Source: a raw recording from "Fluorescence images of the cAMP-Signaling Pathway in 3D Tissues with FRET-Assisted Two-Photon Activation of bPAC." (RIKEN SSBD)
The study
The light-activated adenylyl cyclase bPAC is fused to mTFP1, which absorbs two-photon light and passes energy to bPAC by FRET (2pabPAC), so that cAMP production can be aimed at chosen cells. PKA activity is read with the FRET sensor Booster-PKA in MDCK cysts and mouse liver.

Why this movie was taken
It is one of several liver trials comparing 2pabPAC with controls lacking it or carrying its Y72L mutant. This is a Y72L trial (mutation inferred to disable mTFP1) in hepatocytes, inferred in vivo. Left: sensor brightness. Right: smoothed acceptor/donor ratio over the baseline median, shaded by brightness, blue 0.85 to red 1.45 or more; higher means more PKA activity. Three runs of five frames, about 30 s apart, separated by single black frames: baseline, 0-120 s; after local two-photon stimulation of 3 cells, 400-521 s; after whole-field one-photon light, 578-698 s. Light was presumably given in the pauses, which were not filmed; target positions, times and doses are unknown. Mean of 5 central planes 2 µm apart; 0.530 µm/pixel; no motion or bleaching correction.

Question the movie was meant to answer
With the Y72L mutant, does the PKA sensor ratio change after either kind of light and, if so, where and when?

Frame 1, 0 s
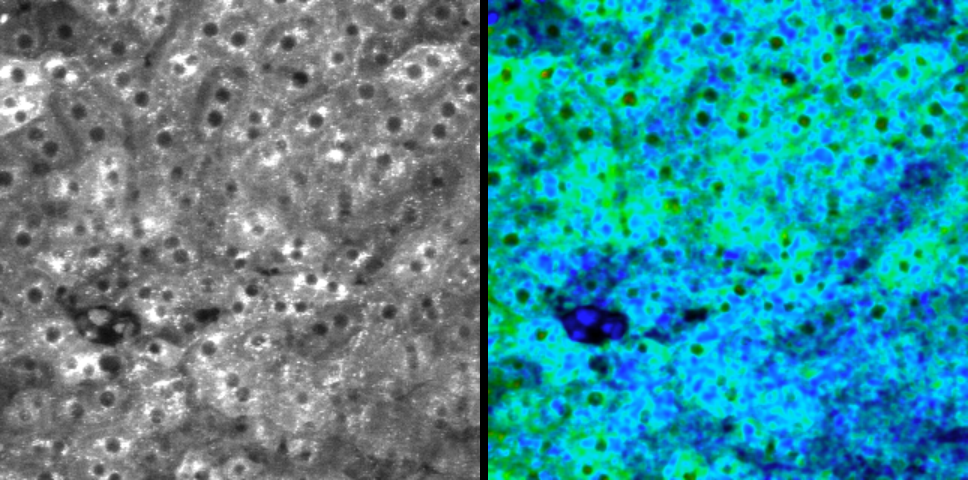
These are hepatocytes packed in plates, probably in a living mouse liver, all carrying Booster-PKA. The sensor largely stays out of nuclei, so each cell shows one or two dark round nuclei, two being common in hepatocytes, within bright cytoplasm. The narrow dark channels between plates are probably sinusoids; the larger dark gap enclosing a few dim, low-ratio bodies is perhaps a vessel or non-hepatocyte structure.

Normally, glucagon acting through Gs drives adenylyl cyclase; cAMP frees PKA's catalytic subunits, which promote glucose release, while phosphodiesterases and phosphatases reverse the signal. Here bPAC replaces the hormone. In intact 2pabPAC, mTFP1 harvests two-photon light and passes the energy to bPAC's flavin. If Y72L disables mTFP1, aiming at three cells should produce little cAMP, whereas one-photon light, absorbed by the flavin itself, should still activate the cyclase.

Before stimulation, PKA activity appears low: most cytoplasm sits near the baseline ratio, with no hepatocyte or cluster standing out as strongly active. Ratios run slightly higher toward the upper left and lower toward the lower right, which could reflect real differences between cells or uneven signal and depth. Sensor brightness varies between cells, probably through expression, and the raised ratios over dim nuclei are unreliable.

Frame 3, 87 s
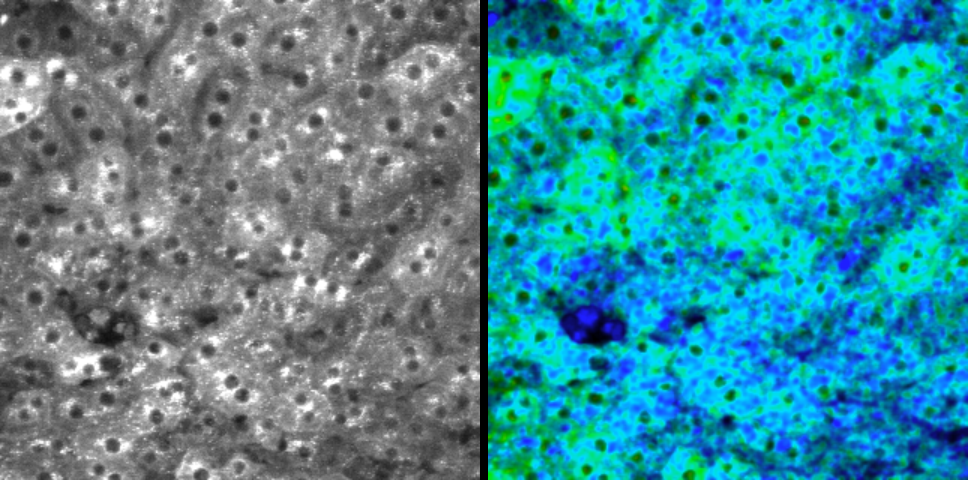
The hepatocytes hold a low, steady level of PKA activity through most of the baseline. Cytoplasmic Booster-PKA ratios stay near the starting value, and the fine patches that rise or fall reshuffle without spreading through a cell or between neighbours. Cyclase output and phosphodiesterase breakdown of cAMP are therefore probably in balance, as are PKA and the phosphatases that reset the sensor. Repeated imaging also causes no visible build-up of PKA activity. This fits Booster's red-shifted design, which in other work keeps its excitation away from bPAC's blue-absorbing flavin.

One refinement: the strongly expressing hepatocytes at the left edge do sit modestly above their neighbours throughout, perhaps through higher resting PKA activity or a brightness-dependent ratio offset.

Several nuclei sharpen or fade, especially in the lower tissue, probably because the living liver shifts slightly in depth. Later responses must exceed this flicker and fill whole cells to count.

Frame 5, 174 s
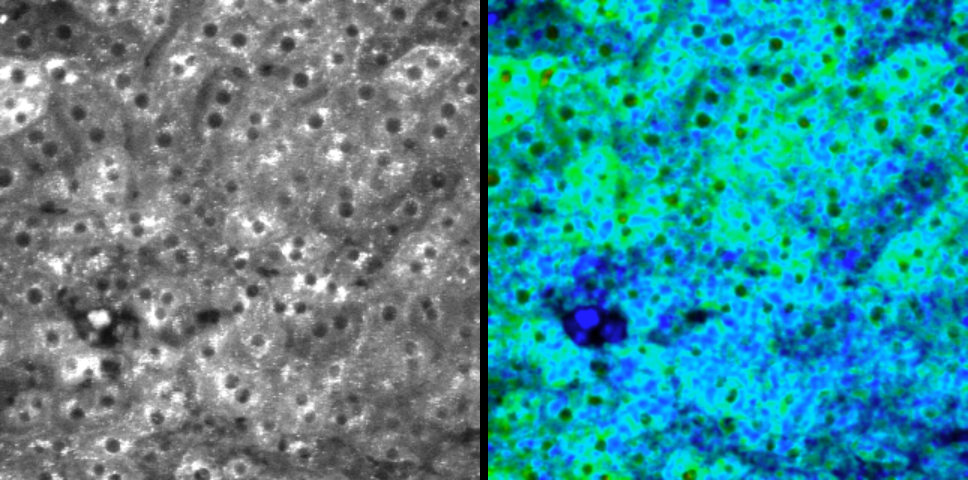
The hepatocytes finish the baseline with PKA activity still low. This is the fifth frame of the first run, so by the stated schedule it falls at about 120 s and before either light stimulus. Cytoplasmic Booster-PKA ratios stay near their starting value, and small raised patches beside nuclei in the centre come and go without filling a cell or passing to a neighbour. The strongly expressing cells at the left edge remain modestly high, so theirs is a standing offset rather than a response.

What changes is which part of the tissue is in focus. Dark nuclei appear in central and lower hepatocytes where cytoplasm had been, while others fade, which fits slow depth drift of a living liver.

One body in the large dark gap brightens and appears larger, yet its ratio stays very low. It probably moved into the imaged planes, and may be an autofluorescent or non-hepatocyte cell; this is not evidence of PKA signalling.

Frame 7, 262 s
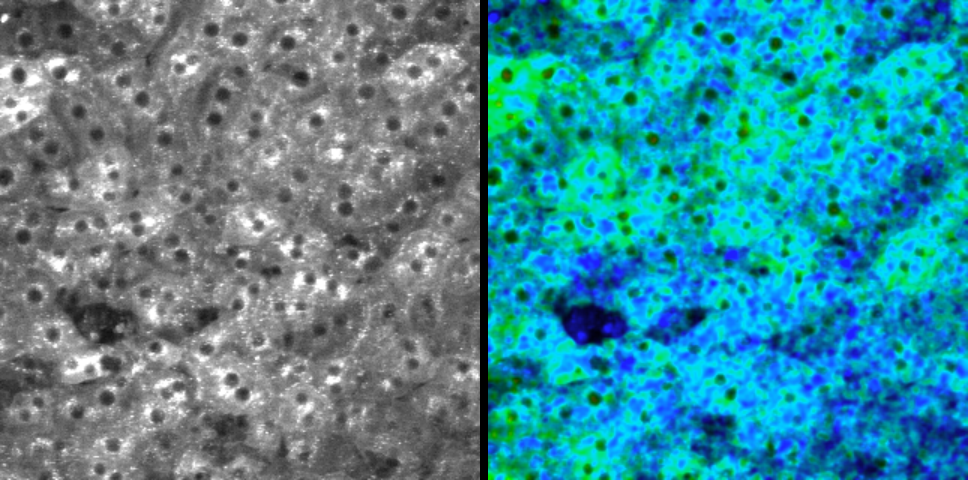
The hepatocytes show no PKA response to the local two-photon stimulation. This is the first frame of the second run, so by the stated schedule it falls at about 400 s, after a pause of roughly 280 s. No cell, and no group of three, has filled with a raised Booster-PKA ratio. The cytoplasm sits about 0.005 below its baseline ratio across the whole field, a uniform shift too small and too even to be signalling and perhaps due to slight bleaching, and the strongly expressing left-edge cells keep their standing offset.

This fits Y72L leaving mTFP1 unable to pass two-photon energy to bPAC's flavin, so little cAMP is made. A brief rise that phosphodiesterases and phosphatases reversed during the unfilmed pause remains possible, as does a lack of working bPAC; whole-field light will help test the latter.

The bright, low-ratio body has left the imaged planes of the large gap while two smaller bodies remain, supporting movement rather than signalling. A cluster of dark patches stands out more clearly among the lower hepatocytes, probably because the liver shifted in depth.

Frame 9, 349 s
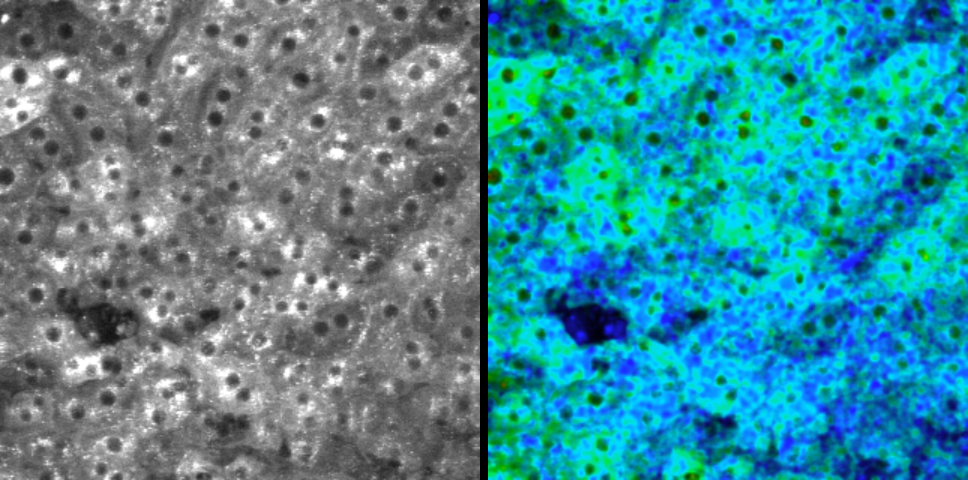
The hepatocytes still show no PKA response about 60 s into the run that follows local two-photon stimulation (third frame, about 460 s by the stated schedule). Cytoplasmic Booster-PKA ratios stay near baseline, and the modestly raised groups at the left edge and upper left-centre were already raised when this run began, so they are not newly activated cells.

Neither a delayed rise nor the falling tail of an earlier one is visible. A brief response is still possible, but it would have to have been erased by phosphodiesterases and phosphatases before filming resumed. Hepatocytes are coupled by gap junctions that in other work pass cAMP (PMC3887319), yet no raised zone spreads from any cell here. This continues to fit Y72L preventing energy transfer to bPAC, though it cannot yet show that the cyclase works.

Nuclei come into focus in the central and lower plates, probably through continued depth drift. Small raised patches among the lower hepatocytes flicker no more than they did before stimulation.

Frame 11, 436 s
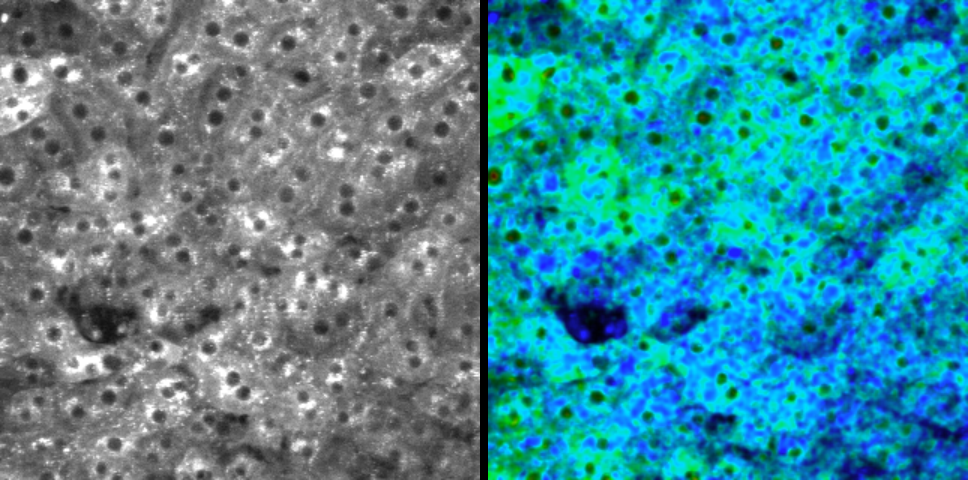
The hepatocytes finish the run after local two-photon stimulation with PKA activity still near baseline. This is its fifth frame, about 521 s by the stated schedule. Across roughly two minutes of filming, no cell or trio has filled with a raised Booster-PKA ratio, and no rise has spread to neighbours. The left-edge cells keep their standing offset, and the upper left-centre group holds the same slightly raised level as in the baseline.

If two-photon light had produced sustained cAMP, target cells should still stand out, unless PKA activity had already reset during the pause. In three trials of intact 2pabPAC from this dataset, local stimulation left a patch of hepatocytes near the middle of the field raised by about 0.2-0.25, still visible through most or all of the following two minutes, in one case after a pause longer than this one. The same central area is flat here. Its silence fits Y72L cutting mTFP1's energy supply to bPAC, but cannot exclude missing or inactive cyclase. This is now the reference for whole-field light, which bypasses mTFP1.

The two small low-ratio bodies in the large gap stay where they have been since the start; they may be cells attached to a vessel lining, but their identity is unknown.

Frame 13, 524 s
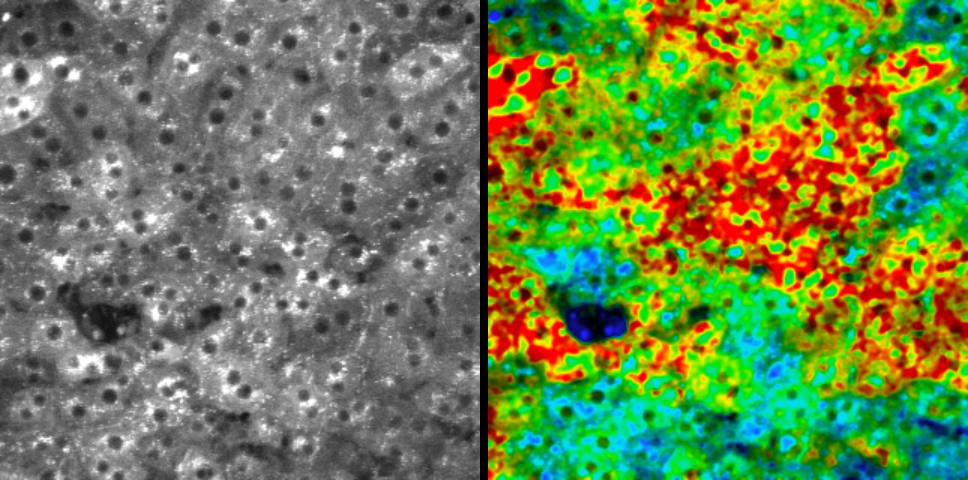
Many hepatocytes have now strongly activated PKA, as expected if whole-field one-photon light excites bPAC's flavin directly. This is the first frame of the third run, about 578 s by the stated schedule. Booster-PKA ratios rise by about 0.4, close to the top of the scale, in a broad central and right-hand band, along part of the upper edge, beside and below the large gap, and in the left-edge cells, far above their standing offset. About three quarters of the tissue rises by more than 0.15. Nuclei and plates stay in nearly the same places, and the bodies in the gap remain low, so depth drift or a global ratio shift is unlikely.

The rise happened within the roughly 57 s unfilmed pause; its onset and order are lost. Probably cAMP freed PKA catalytic subunits faster than phosphodiesterases and phosphatases could reverse the signal.

Much of the lower tissue, the upper right edge and the hepatocytes just above the large gap respond weakly, by under about 0.1, perhaps through uneven bPAC expression, light or cAMP breakdown. Missing or inactive cyclase now looks unlikely in responding cells, including those in the middle of the field, strengthening the Y72L explanation for the earlier silence, although the three targets' exact locations remain unknown.

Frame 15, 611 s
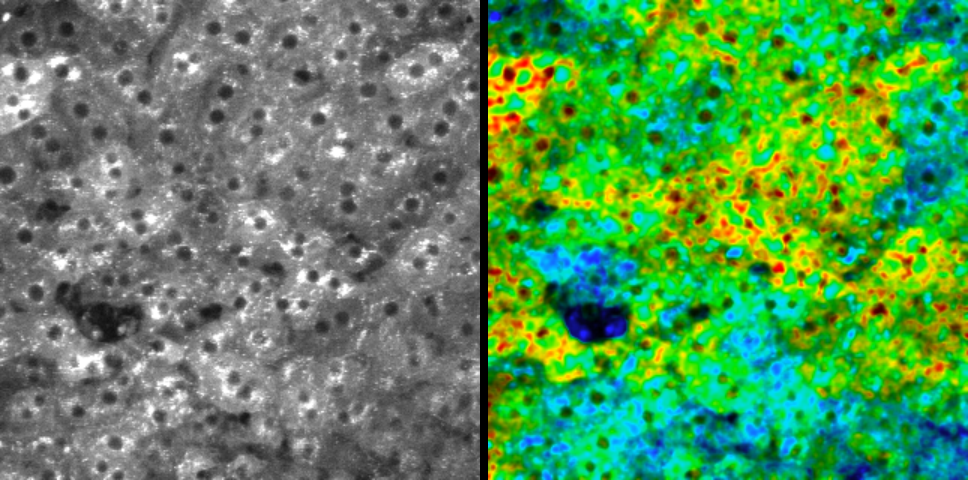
The responding hepatocytes are switching PKA signalling off again. Over roughly 60 s (third frame of this run, about 638 s by the stated schedule), the Booster-PKA ratio in the central and right-hand band falls steadily from about 1.40 to 1.26, so about a third of the rise has gone and two thirds remains. Most nuclei hold their positions, so depth drift cannot explain it.

In neurons, the cAMP signal after a brief flash on bPAC halves in about 10 s, and PKA activity driven by a related membrane-bound version takes about 10 min to reset (PMC8522238). Probably cAMP production has stopped here too: phosphodiesterases are clearing cAMP, PKA catalytic subunits are being recaptured and phosphatases are resetting the sensor.

The response fades in place: weak responders at the right edge and in the lower tissue do not rise as their neighbours fall, so no spread through gap junctions is visible. The left-edge cells remain highest, partly through their standing offset.

This slow recovery bears on the earlier silence: a two-photon response as strong as this one and fading at this pace would probably have left a trace after the roughly 280 s pause, whereas a weak or shorter one could still have been lost.

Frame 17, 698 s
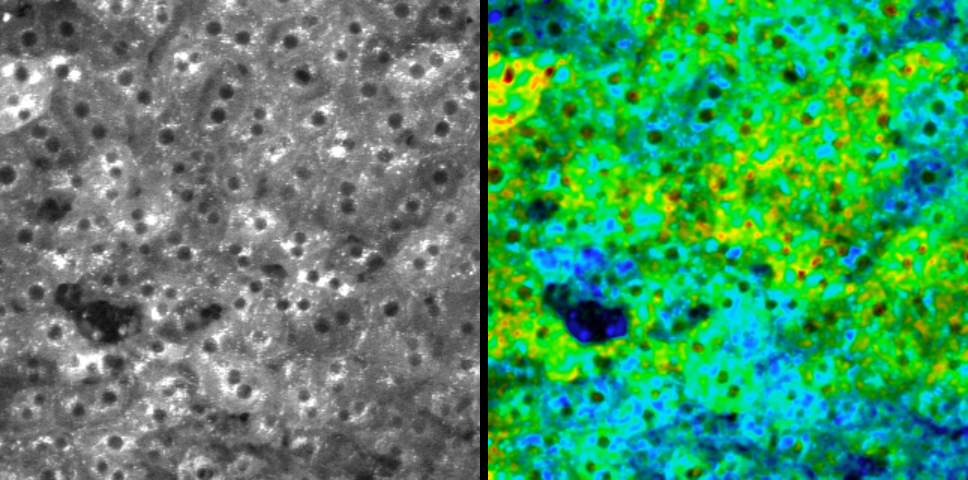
The responding hepatocytes are about halfway back to rest two minutes into this run (about 698 s). The Booster-PKA ratio keeps falling in place and, across the central and right-hand band, now sits near 1.18, so almost half of the rise remains. Strong and moderate responders have lost similar fractions, with a half-time of roughly 110 s, and the fall is gradually slowing. This shared, slowing decline would fit phosphodiesterases clearing a finite pulse of cAMP while phosphatases reset the sensor. The left-edge cells stay highest, partly through their standing offset. Weak responders do not rise, so no spread is visible.

A dark gap near the left edge grows steadily while the ratio falls. A sinusoid may be widening, or the tissue may be shifting in depth.

Overall, this Y72L trial shows no filmed response after local two-photon stimulation, but a strong, patchy, reversible one after whole-field light. That fits a working cyclase whose mTFP1 antenna is disabled. In a matched trial without 2pabPAC, whole-field light shifts the ratio by only about 0.03, evenly and without fading, so a direct effect of light cannot explain the strong response here. One gap remains: a weak or very brief two-photon response could have been lost in the pause.

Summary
Hepatocytes set PKA activity by balancing adenylyl cyclase against phosphodiesterases, and PKA against phosphatases. Here bPAC replaces the hormone-driven cyclase. Intact mTFP1 would pass two-photon energy to bPAC's flavin; Y72L should break that route, leaving direct one-photon activation.

During baseline (0-120 s), PKA activity stayed low and steady, with a small standing offset in the strongly expressing left-edge cells. After local two-photon stimulation (400-521 s), no cell or trio rose above that pattern. In the first frame after whole-field light (about 578 s), many hepatocytes had risen by about 0.4, close to the top of the ratio scale, in a broad central and right-hand band, along part of the upper edge, beside and below the large gap, and at the left edge. Much of the lower tissue, the upper right edge and the cells just above the large gap rose only slightly. Responding cells then declined in place with a half-time of roughly 110 s, so almost half of the rise remained at 698 s. Probably cAMP synthesis had stopped, phosphodiesterases cleared it and phosphatases reset the sensor.

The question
Largely answered. After two-photon stimulation, no PKA response is visible anywhere from 400 to 521 s (labels 262-436 s; compare 174 and 349 s); the field sits about 0.005 lower, evenly. After whole-field light, a strong, patchy rise is present at about 578 s (label 524 s) and about half of it has faded by 698 s.

This fits a working cyclase whose antenna is disabled, and other trials of the dataset support it. With intact 2pabPAC, local stimulation raised a patch of hepatocytes near the middle of the field by about 0.2-0.25 in each of three trials, in one after a pause of about 318 s, longer than the 280 s here. Without 2pabPAC, whole-field light shifted the ratio by only about 0.03, evenly and without fading. A second Y72L trial repeated the pattern seen here. If the targets were central here too, they lay among cells that responded strongly to whole-field light.

Limits remain. The targets are unmarked, the onset and true peak of the one-photon rise were not filmed, and a weak or very brief two-photon response could have faded during the pause.

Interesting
1. Response strength hardly follows sensor brightness: several bright lower hepatocytes respond weakly, while moderately bright central ones approach the top of the scale. The mismatch is clear, its cause unknown: bPAC level, phosphodiesterase activity, lobular zone or light delivery. Staining the same field for bPAC and zonation markers, and applying forskolin or a phosphodiesterase inhibitor, would separate these.

2. Weak responders at the right edge border strongly active cells yet only decline with them. Effective cAMP spread may be limited by breakdown or weak coupling. Confidence is good that no late spread occurred, low on mechanism, since early transfer was unfilmed. Stimulating single cells with intact 2pabPAC, with gap junctions or phosphodiesterases blocked, would test it.

3. The large gap loses its bright body and darkens before whole-field light, and keeps darkening afterwards. A second gap near the left edge only fluctuates until then; its dark area is larger in the first frame after whole-field light and grows steadily, by more than half, over the last run. Depth drift may explain both, but vessel widening is possible for the second. A plasma dye with motion-corrected stacks would decide.

